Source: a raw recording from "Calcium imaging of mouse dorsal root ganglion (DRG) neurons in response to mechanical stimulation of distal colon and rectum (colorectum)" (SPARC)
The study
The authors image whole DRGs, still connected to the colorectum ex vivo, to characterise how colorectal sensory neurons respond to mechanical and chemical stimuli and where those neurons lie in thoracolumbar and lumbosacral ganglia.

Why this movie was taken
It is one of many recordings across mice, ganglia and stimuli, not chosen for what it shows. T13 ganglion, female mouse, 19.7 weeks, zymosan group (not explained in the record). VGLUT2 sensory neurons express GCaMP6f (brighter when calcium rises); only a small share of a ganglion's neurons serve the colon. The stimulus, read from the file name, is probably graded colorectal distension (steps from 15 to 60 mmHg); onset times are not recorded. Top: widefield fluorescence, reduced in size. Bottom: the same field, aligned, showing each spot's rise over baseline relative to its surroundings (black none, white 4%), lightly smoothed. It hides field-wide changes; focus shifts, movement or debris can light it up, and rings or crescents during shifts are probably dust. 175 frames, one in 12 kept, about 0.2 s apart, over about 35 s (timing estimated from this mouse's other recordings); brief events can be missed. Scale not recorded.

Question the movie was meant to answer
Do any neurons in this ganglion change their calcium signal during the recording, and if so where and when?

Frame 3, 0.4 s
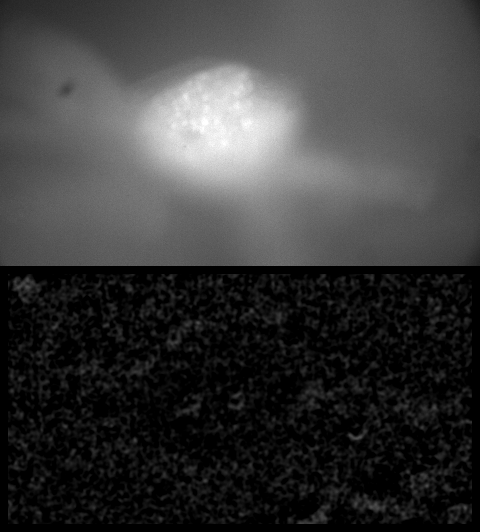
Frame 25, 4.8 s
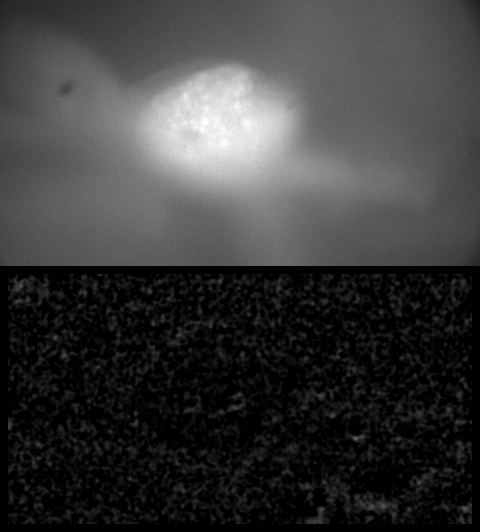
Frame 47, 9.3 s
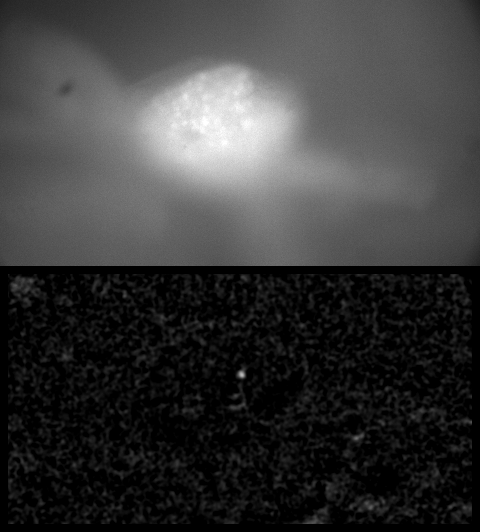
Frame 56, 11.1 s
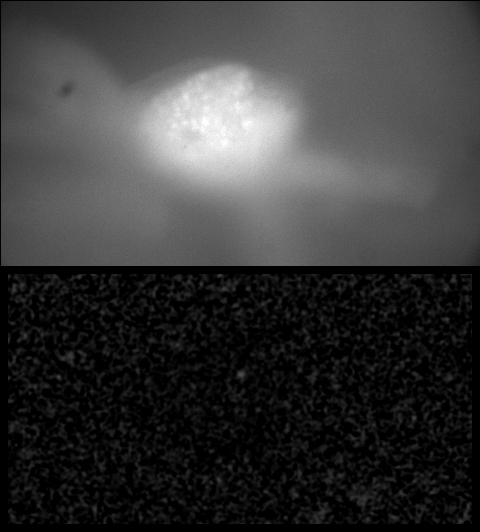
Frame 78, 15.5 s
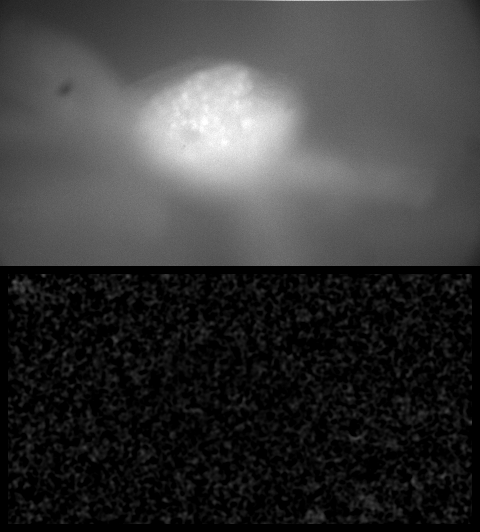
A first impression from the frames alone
One neuron raises its calcium while the ganglion is still, before any visible stimulus step. Seen: a compact, filled spot is detectable at about 7.2-7.8 s, is strong at 8.9-9.3 s (about 3-4% by the notes) and is weak by 9.9 s. The arcs around it do not change with it and no other soma joins. Known: spikes invading a DRG soma open voltage-gated calcium channels, and GCaMP6f brightens quickly and fades over a second or two. Inference: this is probably a short bout of spontaneous spiking, or input from an unstimulated target, in a zymosan-group ganglion. It begins about 3.5 s before the first displacement, so a pull on the tissue does not explain its start.

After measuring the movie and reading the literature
One sensory neuron fires before any visible stretch step
In a mouse ganglion still wired to the bowel, one nerve cell brightened about three and a half seconds before the first visible stretch step and weakly again in a second recording, which fits firing not set off by the stretch, though its trigger was never tested.

What could not be tested comes first: there is no full-rate trace, no pressure log and no nerve block, so why this cell brightened is unknown.

What is seen is one soma in one movie. Sensory neurons of this ganglion carry signals from the colon, and the recording probes their answer to stretch. At (241,108) a filled, neuron-sized spot rises above baseline from 7.2 s and peaks at 9.0 s. It is plain in the deposited fluorescence without registration or smoothing: 4.0% over its surround, and a mean over f36-52 that none of 208 control positions reaches. A blind search of 15,322 ganglion pixels finds no other spot above 1% before the first step. Its centre stays within about a pixel. Movement components with the cell masked are flat, apart from one frame at f49, until the first displacement at 10.7 s. Movement, dust and display processing therefore do not explain it; keeping one frame in 12 could only blur its timing.

The first reader's description needs a correction. The activity does not end at 9.9 s. A single rise and decay does not fit, and three troughs exceed three standard deviations, giving about four rises at 8-9, 10.7, about 13 and 16.1 s. Only the first lies before the step. Steps 2 to 4 bring no sustained response. Single spikes in this preparation give transients of about 1.3 s (PMC7991386), usually above 3% (PMC6513768), so a few spikes would suffice; that is inference.

Does it repeat? Weakly, in one of three other movies of this ganglion: the same soma brightens at 21.8-23.3 s of the shear recording at the same layer (0 of 916 controls as high), but only because its place was known. The two other-layer movies show nothing. In one of these, whose steps match at a fixed lag, a half-size copy of the event would have been detected. Either it is another trial or the cell is out of focus there.

The best reading is a short bout of firing not locked to the visible steps, about 72% likely. An unlogged stimulus that left the ganglion still remains possible, at about 18%. Zymosan as the cause is not supported: a saline mouse has a soma already bright at time zero that decays before its first step, and one movie per group decides nothing.

Spontaneous transients in single ganglion neurons are already known from imaging in inflamed mice (PMC11017743), and ongoing firing of colon-linked neurons from rats with colitis (PMC7811974). The source paper's text describes evoked responses only. What is left as new is one more example, in a T13 ganglion ex vivo.

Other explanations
1. Unseen stimulus (valve action, contraction or handling that did not move the ganglion): about 18%. For: solenoids are program controlled (PMC7991386), no log, T13 lies far from the colon. Against: four 5-s steps are all visible from 10.7 s; no second soma joins at >1%; no response in steps 2-4. Cannot be excluded.

2. Colon afferent answering step 1: about 3%. For: rises at 10.7 and about 13 s fall in step 1. Against: the largest rise precedes the step; steps 2-4 give none, whereas LT-muscular cells respond to all four pressures.

3. Movement, focus, dust, registration or display processing: about 2%. For: PC2 z=3.1 at f49. Against: seen without registration or smoothing, begins 12 frames earlier, filled, fixed centre, 0 of 208 controls.

4. Damage-related or non-spike calcium in the cell, or a satellite glial event: about 5%. Against: repeated rises and recovery; GCaMP is driven in VGLUT2 cells. Not tested.

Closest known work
Nearest: PMC11017743 (opened at passages), spontaneous calcium transients in single mouse DRG neurons by GCaMP6s in vivo during inflammation, blocked by lidocaine. Same: optical, single soma, no applied stimulus. Differs: L4, paw/knee, in vivo, block as proof.

PMC7811974 (opened at passages): rat colitis, S1/L6 colon-linked neurons fire at 0.11-0.55 Hz without stimulus, none in normal rats. Differs: rat, TNBS, electrical, known target.

PMC6513768 (opened at passages): same laboratory, lumbosacral GCaMP6f, spike-size calibration; no relevant passage for 'spontaneous'/'ongoing'.

PMC7991386 (opened at passages): same preparation, evoked responses only.

PMC6971316 (opened at passages): ex vivo mouse lumbar splanchnic nerve, baseline firing before distension is subtracted. Differs: multiunit nerve.

PMC6288476 (opened at passages): review, zymosan lowers the share of silent afferents; no passage on ongoing firing found. PMC3311435 tried, not in the open collection.

Left as new: only that one T13 soma in this ex vivo preparation shows it.

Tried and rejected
Could processing have made it? Registration, spatial normalisation and smoothing: no, it is in unregistered single frames. Keeping one frame in 12 cannot create a bright soma but can alias spike timing, so the number and spacing of rises are uncertain. The baseline is a median, which sets the zero and makes steps 2-4 slightly negative.

Earlier claim withdrawn: six distinct peaks, and a train already established before the step. Only three troughs pass 3 SD, and the dip inside the still period is 1.4 SD.

Same trial as Lyr2_2? Movement correlation 0.97 at 28 frames, debris 0.81, but brightness flicker does not correlate and a programmed protocol would give the same match. Undecided. If it is the same trial, focus must explain the absence: local contrast near the cell is only modestly lower there (1.29% against 1.47%).

Other measurements against: PC2 z=3.1 at f49; 30.8 s peak not clean; shear recurrence below blind threshold; the saline pre-step soma argues against zymosan.

Positive control: the same blind filter finds three step-like somata in the 0612 movie and one decaying soma in the saline movie.

